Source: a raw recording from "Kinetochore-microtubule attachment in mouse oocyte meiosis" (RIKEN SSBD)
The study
The authors ask how the stability of attachments between kinetochores and microtubules is regulated in space and time during meiosis I in mouse oocytes, including how it relates to the stretching of bivalents (paired homologous chromosomes) and to kinase and phosphatase activity at kinetochores.

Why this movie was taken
It is one of several raw recordings of oocytes expressing two kinetochore markers, from the first 5 h of meiosis I, about 5-6 h, and a folder labelled meiosis II. Left, confocal fluorescence, a maximum projection of 17 planes 1.5 µm apart: green, Hec1-mEGFP (outer kinetochore); magenta, tdTomato-CENP-C (inner kinetochore). Right, transmitted light, middle plane only. Field 27 µm, 0.060 µm per pixel; 14 frames about 19.5 min apart, 0 to 253.2 min; two are missing and black. The stage at time 0 is not recorded. No treatment is stated; "Nuf" in the file name is unexplained. Projection hides depth, and the long interval hides fast movements. Whole-field jumps are probably re-centring. Images are smoothed, gamma 0.8, with fixed contrast per channel, so a weak channel may show mostly background; bleaching is uncorrected. Signal outside kinetochores should not be assumed to be kinetochore.

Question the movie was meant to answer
How are the two marker signals distributed relative to each other, and how does their arrangement change, if at all, over these hours?

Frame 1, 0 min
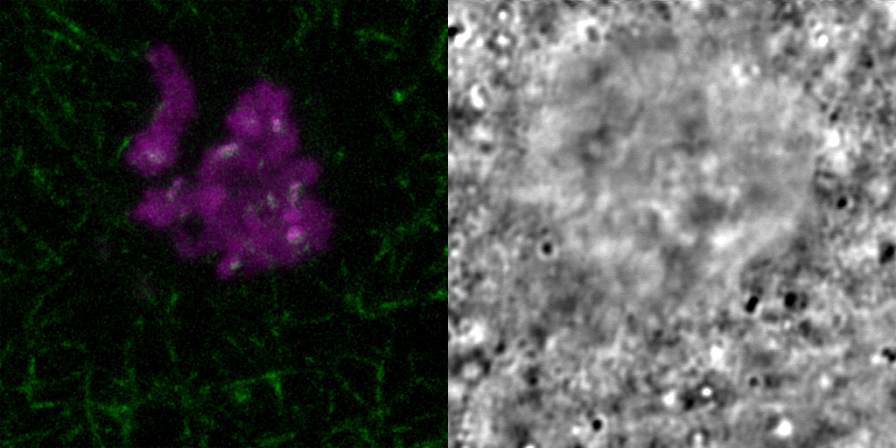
Mouse oocytes enter meiosis I with 20 bivalents, each a pair of homologous chromosomes joined by crossovers. Each homolog builds a kinetochore: CENP-C sits on the centromere, and outside it Hec1, part of the Ndc80 complex, binds microtubule ends. The oocyte has no centrioles, so in other work its spindle assembles around the chromosomes over hours from many microtubule-organizing centres. Attachments are often wrong at first; Aurora kinases destabilise them and phosphatases such as PP2A-B56 counteract this. The recording asks where the two kinetochore layers lie as bivalents become organised and perhaps stretched.

Here the chromosomes are clumped without a plate or two-sided order, with one long piece, probably a bivalent, lying apart. They occupy a smooth, organelle-poor area about 18 µm across, with no distinct nuclear rim or nucleolus, which suggests a time near nuclear envelope breakdown. CENP-C signal coats whole chromosomes as well as brighter spots, perhaps because excess tagged protein binds chromatin. Hec1 joins several of those spots, so outer kinetochores are at least partly assembled. Hec1 also marks thin filaments in the surrounding cytoplasm, excluded from the chromosome area; these are probably microtubules decorated by expressed Hec1, though no microtubule marker confirms it. No spindle is evident.

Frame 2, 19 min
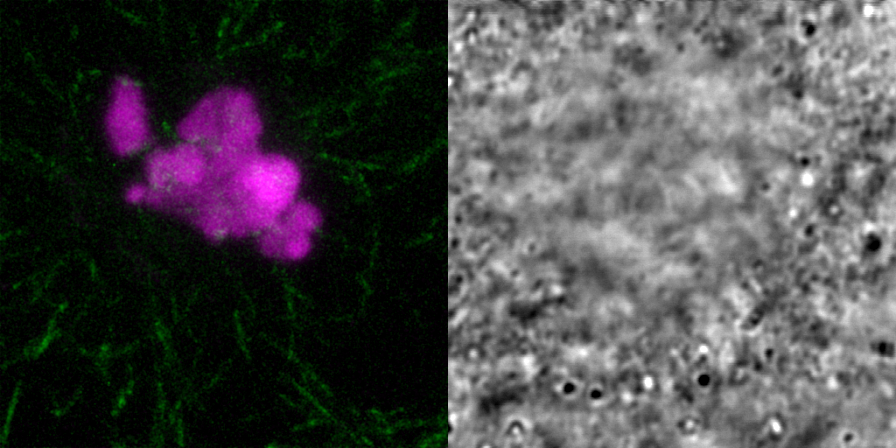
The chromosomes are probably still condensing: the clump has drawn into smoother, thicker lobes, and the gaps within it have largely closed. The separate piece, presumably a bivalent, has shortened from about 8 to 5 µm, although tilting could also shorten it in projection. It is still apart, and no plate or spindle axis has appeared.

CENP-C signal over whole chromosomes has roughly doubled, and one lobe is brighter still, while the chromosomes' outline has shrunk by only about a fifth. Compaction alone is unlikely to account for this, and a maximum projection does not add up overlapping layers, so more tagged protein has probably bound chromatin. That glow hides the centromeric spots, so it cannot report inner-kinetochore position here. Hec1 is now only faint grains, including some at one end of the lone piece; whether kinetochores have lost Hec1 or simply turned or blurred is unclear.

The Hec1-marked filaments still stay mostly outside the chromosome area, but several now point toward it. The smooth area's edge has become less distinct, consistent with nucleoplasm mixing with cytoplasm after envelope breakdown, though a focus shift could contribute.

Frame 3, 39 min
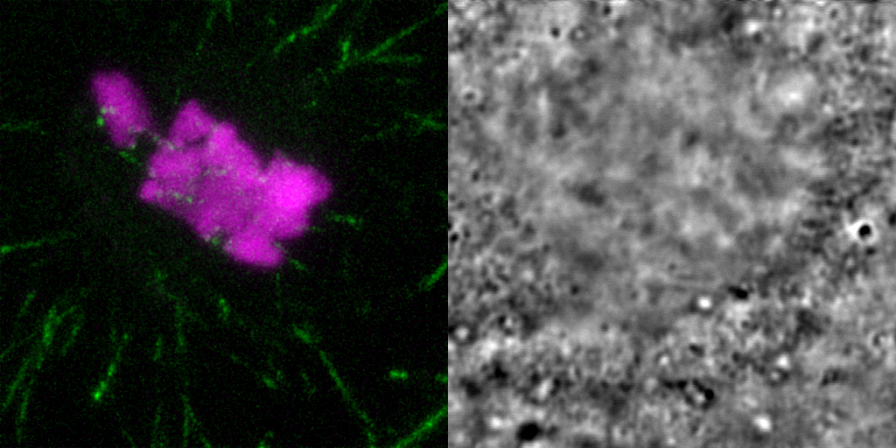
The chromosomes remain one unordered mass, but a faint, diffuse zone of Hec1 has now built up around them, the first sign that the cytoplasm here is being organised. Within about 3 µm of the chromosomes Hec1 is roughly 1.7 times the level further out, whereas at 0 min there was no such excess. The zone may be an early, apolar spindle whose microtubules are lightly decorated, or soluble Hec1 filling a space that organelles leave free. Outside it, the Hec1-marked filaments are longer and straighter, and many run roughly radially toward the chromosomes. Bundling, or growth from organising centres outside the field, could produce this. Most still stop short, although a few short segments lie close to the chromosome edge. No poles or spindle axis are visible.

The small lobes at the far end of the clump have merged into it. The lone piece, still about 5 µm long, has tilted into line with the clump, with Hec1 grains in the narrow gap between them. Early microtubule contacts could turn or draw it in, but drift or rotation would look similar.

Hec1 spots are clearer along the lone piece's side and the clump's margin, which argues against wholesale Hec1 loss at 19 min. Some may be filament ends. CENP-C still coats whole chromosomes, so kinetochore pairs and bivalent stretch cannot be read.

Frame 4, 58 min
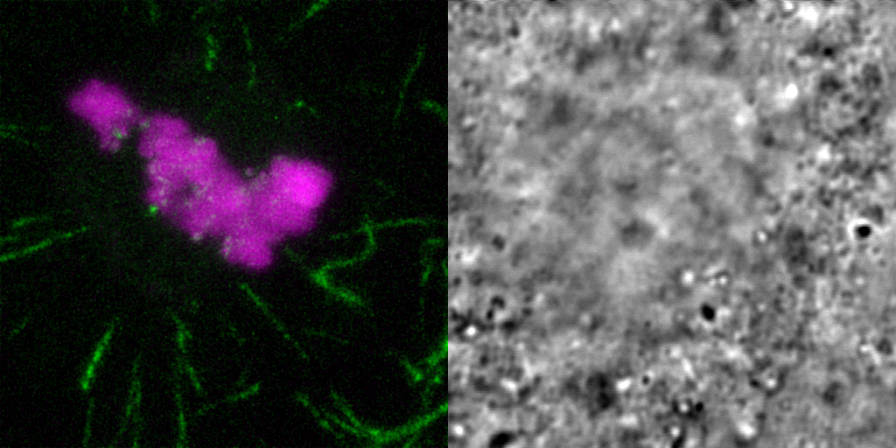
The chromosomes are being rearranged, but no spindle has yet ordered them. The mass has become narrower and more irregular, with a deep notch beside its brightest lobe and a small gap inside. The lone piece, probably a bivalent, has turned again and now almost touches the main mass. Early microtubule forces could do this, but rotation in depth could also change these outlines.

Hec1 now appears as more discrete grains on the chromosomes, mainly along one flank and on the lone piece's inner side. A small body projecting into the notch carries both markers and is perhaps a kinetochore standing clear of the CENP-C chromatin glow. Sister or homolog pairs still cannot be assigned.

The Hec1-marked filaments have not converged further. Several are curved or bundled, especially at the periphery, and most still stop short of the chromosomes. This weakens my 39 min suggestion of progressive radial organisation; any microtubules acting on the chromosomes may be too fine or poorly decorated to see.

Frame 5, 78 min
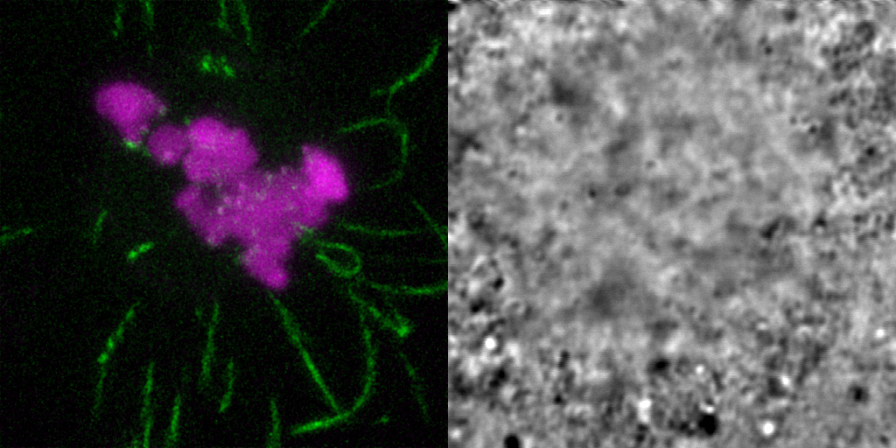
The chromosome mass is loosening into separate lobes, and microtubules now appear to reach one side of it. A rounded body about 2.3 µm wide, perhaps one bivalent or part of one, stands between the lone piece and the main mass. Clefts have deepened around the neighbouring lobes, and one lobe projects further out. Pulling or pushing by microtubules could separate chromosomes this way, though rotation in depth could also expose them.

Hec1-marked filaments are longer and more numerous, and several end in a fuzzy Hec1 patch at the chromosome edge. This partly revives the idea of contact, but projection cannot show whether they bind kinetochores. Some filaments curve into hairpins, perhaps buckled or bundled microtubules. There are still no poles or spindle axis.

Small CENP-C spots are clearer near the internal gap, where chromatin glow is weaker, and a few lie beside Hec1 grains. A brighter Hec1 patch sits at the lone piece's inner end. Homolog pairs remain unassignable, so stretch cannot be judged.

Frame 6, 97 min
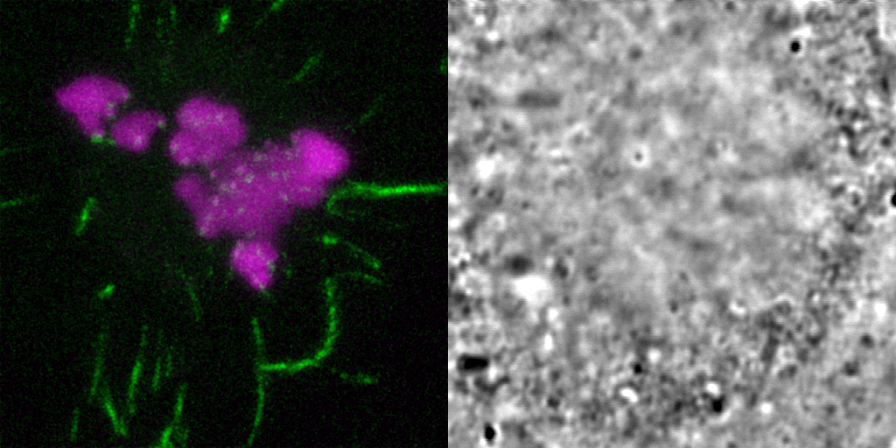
The chromosomes are individualising and spreading out, still without a plate or spindle axis. The rounded body has left the main mass, opening a gap of about 0.6 µm, and has moved outward with the lone piece. The neighbouring lobes are now nearly detached, and the far lobe has become a compact, almost separate body. Because several bodies separate together, real spreading is more likely than rotation alone. In other work, early microtubule forces and chromosome-arm repulsion spread chromosomes, but neither is resolved here.

Kinetochores are easier to pick out: several CENP-C spots on the main mass have Hec1 beside or over them. The main reason is probably that CENP-C is leaving, or bleaching on, chromosome arms, whose signal is now about a quarter below its 39 min level, while the centromeric spots have not dimmed. The rounded body has a Hec1 spot at one corner and a CENP-C-rich spot about 1.7 µm away. They could be one bivalent's two kinetochores, but stretch cannot be inferred.

The fuzzy Hec1 patch at the chromosome edge is gone. A thick Hec1-marked bundle now ends near the brightest lobe, so filament contact there was not stable or was only projected overlap.

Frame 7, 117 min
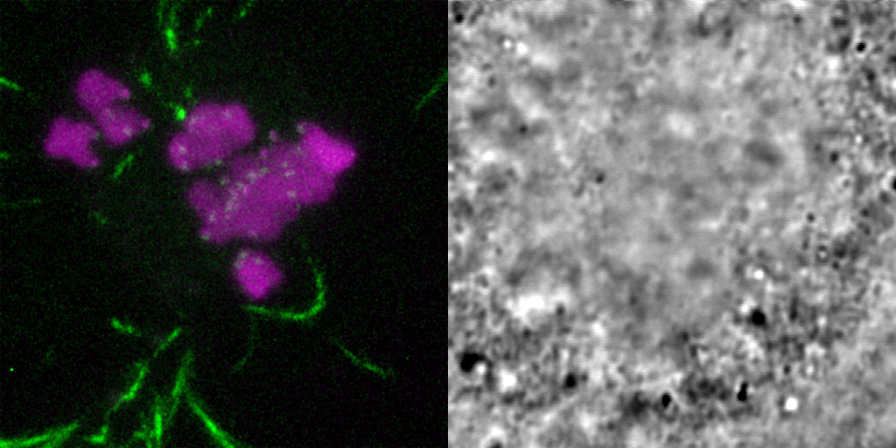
The chromosomes continue to individualise, and some kinetochores are becoming ordered before any spindle axis is visible. The outer pair now reads as three bodies, because the lone piece appears split into two lobes about 2.5-3 µm wide. The "lone bivalent" of earlier notes may therefore have been two overlapping bivalents, although turning could also expose a second arm. This group's gap from the main mass has doubled to about 1.2 µm, and the far body has fully detached.

On the main mass, paired CENP-C and Hec1 spots form a loose diagonal row about 5 µm long, near the cleft beside the neighbouring lobe. In other work, early microtubule forces arrange bivalents into a belt, and this could be a start, but rotation may simply show kinetochores edge-on. Homolog pairs and stretch remain unreadable.

The Hec1-marked bundle near the brightest lobe is gone, again suggesting no lasting contact there. Other bundles fan out below the chromosomes, and Hec1 grains lead to a bright spot at one lobe's edge, perhaps a filament tip.

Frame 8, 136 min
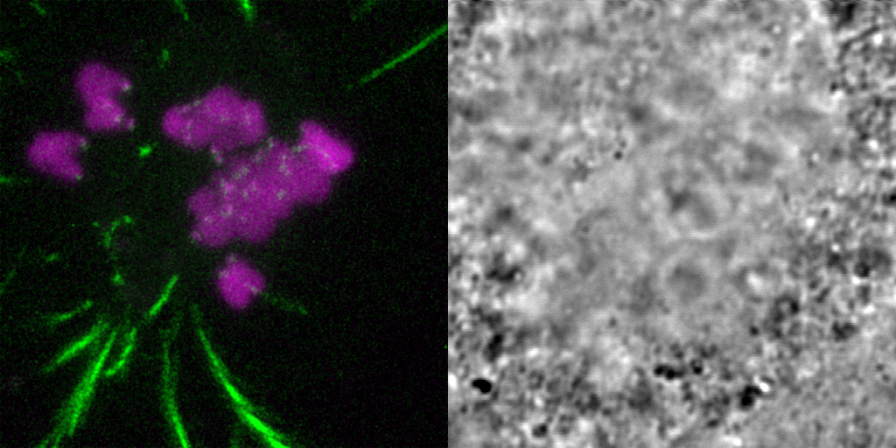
The chromosomes keep spreading, and kinetochores on the outlying bodies now tend to face inward. The outer group's gap from the main mass has widened to about 1.9 µm, and its middle body now looks joined to the upper one, leaving the left body alone. CENP-C and Hec1 spots lie mainly on the sides facing the main mass. In other work, the prometaphase belt holds kinetochores inward and arms outward; this could be an early version, although rotation could mimic it.

On the main mass, the diagonal row has broadened into scattered clusters, which weakens my 117 min reading of linear ordering. The detached lower body shows kinetochore spots about 2 µm apart, but turning could explain this as well as bivalent stretch.

Hec1-marked bundles below are thicker, longer and straighter, suggesting microtubule growth or bundling. Their tips still stop 2-3 µm short of chromosomes. A faint filament near the lower body's outer spot may be a contact, but no spindle axis has formed.

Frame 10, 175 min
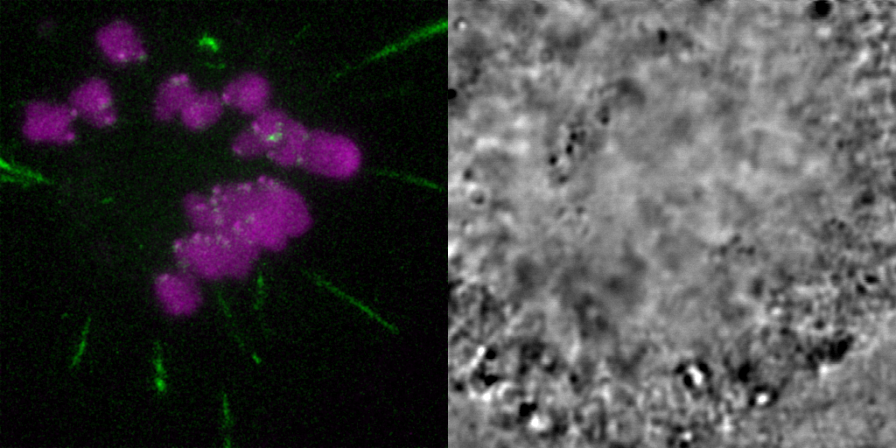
Over this 39 min gap the chromosomes have opened from a clump into a broad arc around a largely chromosome-free centre, a step toward the prometaphase belt, in which other work describes chromosomes moving along the surface of a spherical spindle to its rim (PMC12457643). The upper mass has broken into a chain of rounded bodies about 2.5 µm wide, and the outer group is again three bodies, as at 117 min, so their joining at 136 min was probably contact or overlap. The faint round zone of diffuse Hec1, about 17 by 14 µm, now fills the centre, with many bodies on or near its rim. It is no wider than at 117 min, so the bivalents seem to have moved to its edge rather than been carried by its growth. If it is the young spindle it is still apolar, and the forces are not seen.

Many CENP-C and Hec1 spots on the lower mass and outer bodies lie toward this centre, which strengthens the belt reading. At least one upper body has its spots on the outside, so the order is incomplete. Homolog pairs and stretch remain unreadable. A bright Hec1 patch on the right-hand cluster lacks matching CENP-C and may be a filament piece.

The thick peripheral bundles have given way to thinner, roughly radial segments, a few within about 1 µm of chromosomes. Microtubules may have turned over, or bundles left the imaged depth.

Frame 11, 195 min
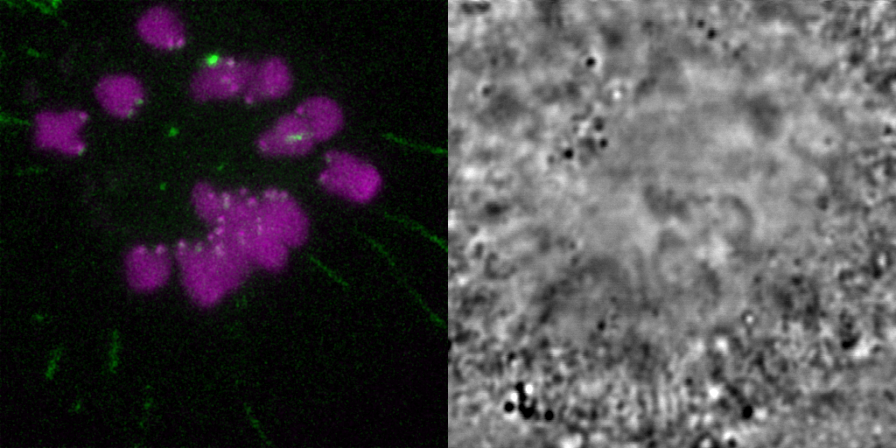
The chromosomes have opened into a nearly complete ring around a wider empty centre. About two-thirds of the kinetochore spots lie on the inner side of their body or mass, much as at 175 min, so the prometaphase-belt reading holds but orientation has not clearly improved. The gap between upper and lower groups has grown from about 4 to 5 µm, and the end body of the upper chain has detached. CENP-C and Hec1 spots line the lower mass's inner edge. One upper body still carries a spot outside, so ordering remains incomplete.

Several isolated bodies now show two inward-facing spots about 1-2 µm apart, plausibly a bivalent's two homologous kinetochores. If the ring is seen down a forming spindle axis, bioriented pairs should lie largely in depth. Their sideways separation therefore suggests incomplete biorientation or a tilted ring, and is not a measure of stretch.

Microtubules may push the arms outward, but the centre shows only the diffuse Hec1 zone, still round and about 16 by 14 µm, and a few specks. The specks and a bright patch touching an upper body lack matching CENP-C, so may be filament pieces or aggregates.

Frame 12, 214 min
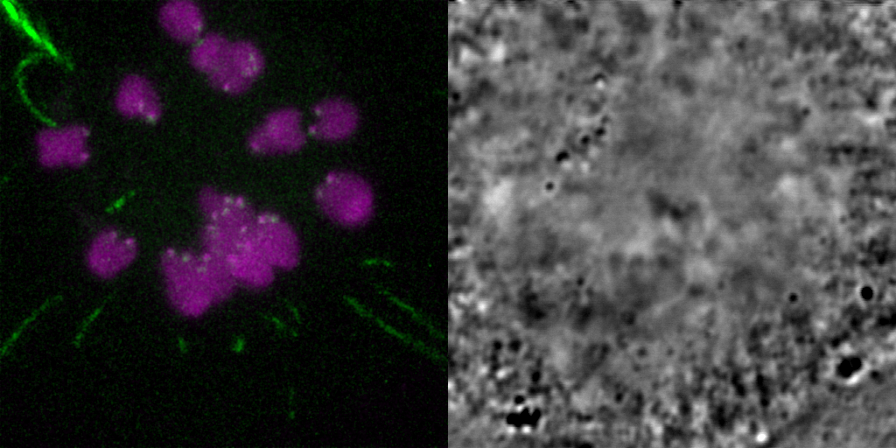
The ring is still opening by the separation of individual bodies, and more kinetochores face its centre: about four-fifths of the paired spots are on the inner side, up from two-thirds. The body at the lower left has moved away from the lower mass, widening their gap from about 0.4 to 1.5 µm, and two overlapping bodies on the right now lie apart. Both the lower-left body and the outer right one carry two inward-facing CENP-C/Hec1 spots, supporting the reading of single bivalents. The upper end body has touched its neighbour again, and that neighbour still has spots on its outer side, so ordering remains incomplete.

Hec1 should lie outside CENP-C, but the two layers are not resolved here: over the isolated bodies Hec1 averages only about 0.03 ± 0.02 µm closer to the ring's centre than CENP-C, too little to separate from zero.

The bright Hec1 patch and the central specks have gone, which favours transient filament pieces over kinetochores, while a new short streak lies inside the ring between two left-hand bodies. A thick Hec1-marked bundle and a hooked filament now approach the left-hand body on the side away from its spots, so any contact there is probably with chromosome arms. No poles are visible, and stretch remains unreadable.

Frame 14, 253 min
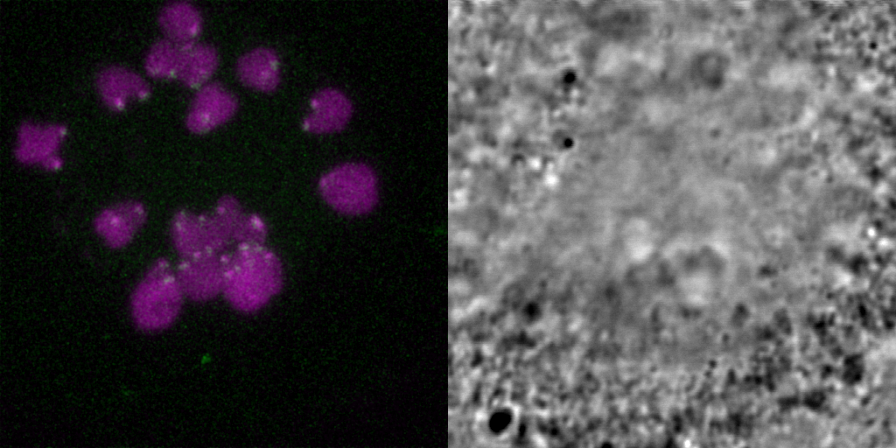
Over this 39 min gap the ring widens a little more, but no metaphase plate forms: the outermost left and right bodies now lie about 19 µm apart, up from 17. The upper bodies have rearranged, and one now sits inside the ring. The lower mass has opened into two tiers, with paired CENP-C and Hec1 spots lining the boundary between them. Some kinetochores point outward or along the ring, so ordering is still incomplete.

Two left-hand bodies are notched, each with a kinetochore at both inner corners. The outermost has looked this way since at least 136 min, and its two kinetochores have stayed 1.4-2.1 µm apart with no steady increase. It is probably one bivalent with both homologs' kinetochores facing the ring's centre, and it shows no progressive stretch; tilt could hide or mimic small changes.

The Hec1-marked filaments have almost vanished while kinetochore Hec1 is no weaker, so neither general bleaching nor overall Hec1 loss explains it; the filaments may have disassembled, released Hec1 or left the imaged depth. The diffuse Hec1 zone persists inside the ring, still nearly round at about 18 by 15 µm. If it marks the spindle, then either no bipolar axis has formed or the axis points along the line of view; these frames cannot decide.

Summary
In mouse oocyte meiosis I, each bivalent's kinetochores must attach to microtubules that assemble around the chromosomes without centrioles. At 0 min the chromosomes lay clumped in an organelle-poor area, probably near or just after nuclear envelope breakdown, with Hec1 already at several CENP-C spots. The clump compacted by 19 min and changed outline until 58 min. A faint diffuse zone of Hec1 built up around it by 39 min and stayed about 16-18 by 13-15 µm, nearly round, from 58 min on. From 78 to 136 min the clump loosened and shed rounded bodies, probably single bivalents or small groups. By 175 min these formed an arc, and by 195-253 min a ring around the Hec1 zone with most, but not all, visible kinetochores facing inward. This resembles the prometaphase belt, in which chromosomes travel over the surface of a spherical, not yet bipolar spindle to its rim (PMC12457643). The Hec1 zone is probably that spindle's territory, but no tubulin marker confirms it, no poles were seen and the forces are inferred. Hec1-marked cytoplasmic filaments lengthened and bundled, thinned after 136 min, and had nearly vanished by 253 min. No metaphase plate or anaphase was seen.

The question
The movie answers this partly. Hec1 is concentrated in kinetochore spots, beside or over CENP-C spots, whereas CENP-C also covers whole chromosomes. That balance changes: CENP-C on arms more than doubles by 39 min, then falls by about half by 253 min, while centromeric CENP-C spots gain contrast, from about 0.1 of the arm level at 19-58 min to about 0.5 at 175-253 min. Hec1 at the brightest kinetochores shows no such fall. The arrangement also changes: scattered in the clump (0-58 min), clearer clusters as bodies separate (97-136 min), then mostly inward-facing around a ring (about two-thirds of paired spots at 175-195 min, about four-fifths at 214-253 min). No offset between the Hec1 and CENP-C layers is resolved. Spots 1-2 µm apart on single bodies are probably homologous kinetochores; one pair followed from 136 min shows no steady increase. Projection prevents measuring stretch, and attachment stability is not shown at all.

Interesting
1. Hec1 appears in two places besides kinetochores: filaments outside the chromosome area, and the diffuse zone inside it. In another oocyte of this set the filaments already surround an intact nucleus, and at 5-6 h the diffuse zone is clearly spindle-shaped, about 26-30 by 15 µm, with few filaments left. The zone is therefore probably the spindle region (moderate confidence), through light decoration or soluble Hec1 where organelles are excluded. The filaments may be a separate microtubule population or Hec1 assemblies; bleaching alone does not explain their loss, because kinetochore Hec1 persists. A tubulin marker, nocodazole, lower expression and a microtubule-binding mutant of Hec1 would discriminate.

2. CENP-C coats chromosome arms only for a time. In the oocyte with an intact nucleus it marks only spots; coating appears later and then fades while the spots persist, in other oocytes as well as this one. Tagged protein probably binds chromatin after envelope breakdown and is later lost or bleached there (moderate confidence). Expression titration, antibody staining of uninjected oocytes and an untargeted tdTomato control would test this.

3. The ring opens without the Hec1 zone clearly widening, so bivalents appear to move to its rim one by one, and some kinetochores still face outward at the end. Arms may be pushed to the spindle surface before kinetochores gain tension (low to moderate confidence). Three-dimensional kinetochore tracking with a spindle marker, plus cold-stable attachment assays and inhibition of the chromokinesin Kid, would test this.

